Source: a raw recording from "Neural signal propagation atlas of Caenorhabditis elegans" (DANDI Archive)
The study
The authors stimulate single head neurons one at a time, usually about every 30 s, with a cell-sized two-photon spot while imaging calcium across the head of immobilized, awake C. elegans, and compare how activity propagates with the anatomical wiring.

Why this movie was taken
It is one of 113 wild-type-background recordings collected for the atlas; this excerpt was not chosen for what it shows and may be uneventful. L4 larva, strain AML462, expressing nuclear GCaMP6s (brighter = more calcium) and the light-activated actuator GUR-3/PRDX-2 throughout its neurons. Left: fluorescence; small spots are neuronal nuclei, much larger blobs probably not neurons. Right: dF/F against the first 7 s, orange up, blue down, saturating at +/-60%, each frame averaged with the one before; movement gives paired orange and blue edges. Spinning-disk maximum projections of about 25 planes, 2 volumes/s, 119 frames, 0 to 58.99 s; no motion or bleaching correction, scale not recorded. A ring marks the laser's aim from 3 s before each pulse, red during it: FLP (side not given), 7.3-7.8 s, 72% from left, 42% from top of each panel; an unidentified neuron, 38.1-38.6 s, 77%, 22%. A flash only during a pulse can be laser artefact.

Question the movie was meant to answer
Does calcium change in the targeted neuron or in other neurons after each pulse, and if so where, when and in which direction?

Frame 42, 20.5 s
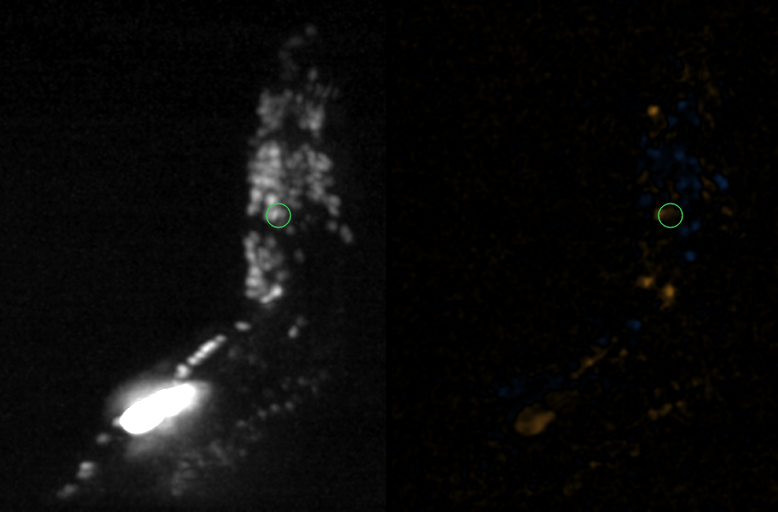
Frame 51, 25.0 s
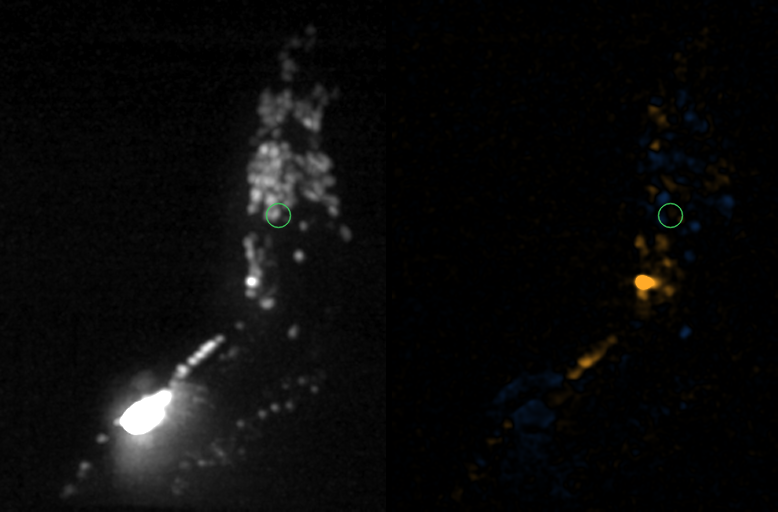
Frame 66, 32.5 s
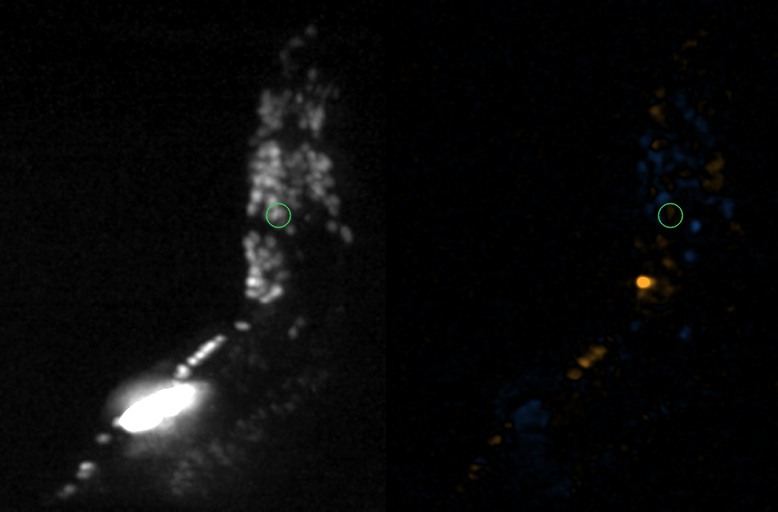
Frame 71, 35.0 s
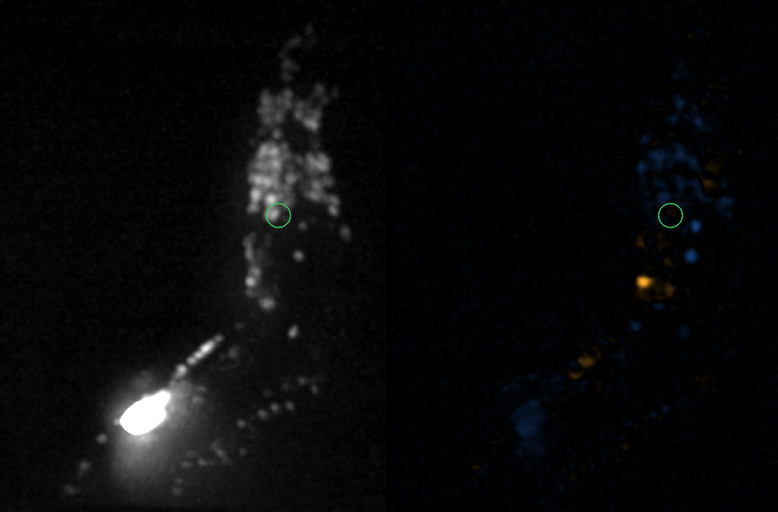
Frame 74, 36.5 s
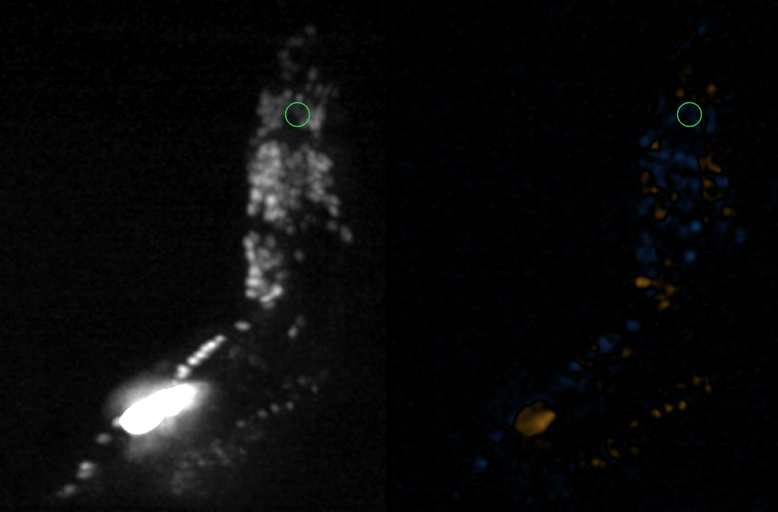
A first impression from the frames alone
Single neuron has a large, slow calcium bout with no laser on. The frames show one nucleus beginning to rise near 20 s, climbing steeply at 21-22 s, saturating the dF/F display at 23-28 s and then shrinking over about 20 s to a trace by 45 s. It stays in place and is bright in both depth phases (for example 23.5 and 25.0 s), and it is also visibly brighter in raw fluorescence, so sampling or movement cannot explain it. The onset is 12-13 s after the FLP pulse, late for direct synaptic spread. Inference: a spontaneous bout is simplest, but slow peptide drive or a delayed state switch after FLP is possible. Neighbours rose and fell with it, which may be its glow or coupled cells.

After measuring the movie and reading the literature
A few clustered neurons brighten slowly between pulses
In one held-still worm, one neuron just behind the head brightened strongly about 13 seconds after a laser pulse and faded over about 20 seconds, at least two others brightened with it more weakly, and whether the pulse caused this cannot be decided from the clip.

What cannot be said comes first. This clip holds one bout in one worm, every movie carries pulses, and the red channel, cell names, whole recording and unc-31 data were unavailable. Cause is untested.

What is seen is solid for one cell. A nucleus near the ventral edge of a cluster behind the main head ganglia leaves baseline at 20.5 s, is half-way up at 21.3 s, plateaus to about 29 s at roughly 2.4-2.7 times resting brightness, and decays with a time constant near 10 s. Both depth phases show it after shared flicker is regressed out (z 13.2 and 11.1).

Could processing have made it? Drift is at most 0.4 px. Maximum projection can hide or swap cells in depth, but would not by itself produce the same slow bout in both phases. The display clips, so amplitude is a lower bound. Smoothing spreads glow by only about 8-12 px. Frame averaging affects the right panel, which was not used for traces. Excerpting matters most: it removes the baseline rate of such bouts.

"Single neuron" is probably too narrow. In the stable phase, nuclei 32 and 44 px away rise by 0.50 and 0.37 within half a second of it, well above equal-radius controls. The first also rises weakly in the other phase (z 3.2); the second does not (z 0.4), though it is three times dimmer there. A touching cell probably joins; one just behind may be glow. Bright neighbour (277,291) does not follow.

Was FLP responsible? FLP rose by only about 10-20%. In the only other FLP movie no comparable posterior bout followed (0 of 1), although the ringed FLPR nucleus rose slowly with similar latency. Elsewhere 23 slow bouts occur in 4 of 5 movies, 0.9-28.9 s after the last pulse, 13 of them at 10 s or later; but 10 cluster after one pulse in rec_16073388. So the bouts look loosely timed, not proven spontaneous.

The simplest reading is intrinsic slow activity in a few motor-circuit cells (about 65%). The nearest opened paper, PMC7014571, describes retrovesicular motor neurons with slow rises and plateaus in immobilized worms; kinship is inferred from position and shape only. Against it, the source paper reports very little spontaneous activity at this light level. It does compare responses with transients from unstimulated recordings, so such events are anticipated in its statistics. The passages read do not describe this one. What remains new is a single instance: a well-measured, ordinary slow bout, likely in several cells.

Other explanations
1. Delayed effect of the FLP pulse by peptide, GUR-3 chemistry or a multi-step route (~15%). For: FLP rose by ~0.1-0.2 until ~18 s (+0.3 at 7.5 s may be laser light); in the other FLP movie the ringed FLPR nucleus rose from ~19-20 s, at similar latency. Against: 0 of 1 repeats in the posterior chain; abrupt rise after 13 s; bouts also occur after non-FLP targets.
2. Other evoked causes: carry-over from earlier pulses or activation by imaging light (~15%). Not testable in this excerpt; the paper holds imaging light to be well below the actuator threshold.
3. Artefact of movement, depth, bleaching or laser (~3%). Against: drift <=0.4 px, two phases, survives regression of shared flicker. No calcium-insensitive channel was available.
4. True event, but N alone, neighbours being glow (~10%, independent of the causes above). Against for w and v: equal-radius control. For: v absent in one phase; open for (252,293), weakly excluded for N2.

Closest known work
PMC7014571 (opened): immobilized worms; four RVG neurons more active in forward command states; VB02, DB01 and DB02 rise slowly and plateau, VB01 is spike-like. Same: immobilization, RVG (here by position only), few cells, slow plateau. Differs: theirs are identified and tied to AVA; here there are no identities or AVA read-out, one ~15-20 s bout dominated by one cell, in a stimulated worm. What is left as new: only this single instance.
PMC10632145 (opened): same dataset; evoked and unc-31-dependent propagation; this bout not described in passages read.
PMC6162336 (opened): FLP-20 peptide from touch receptor neurons gives minutes-long arousal; slow peptide effects exist, but different neurons and no RVG calcium.

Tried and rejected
- Glow for all neighbours: rejected for w, and for v in one phase; not for (252,293).
- Depth jitter: real, shared by unrelated nuclei in one phase; N's bout survives its regression.
- Whole-head switch: not evident, but a check's 796 peaks include noise and gut and are not a neuron count; 2 of 76 other nuclei had bouts at other times.
- FLP link: 0 of 1.
- Second pulse ending the bout: decay began ~29-30 s, before 38.1 s.
- Positive controls: the detector found N unprompted in both phases; injected bouts recovered in 72/74 nuclei of this movie. N itself was left out of a check's nucleus list by its brightness cap.

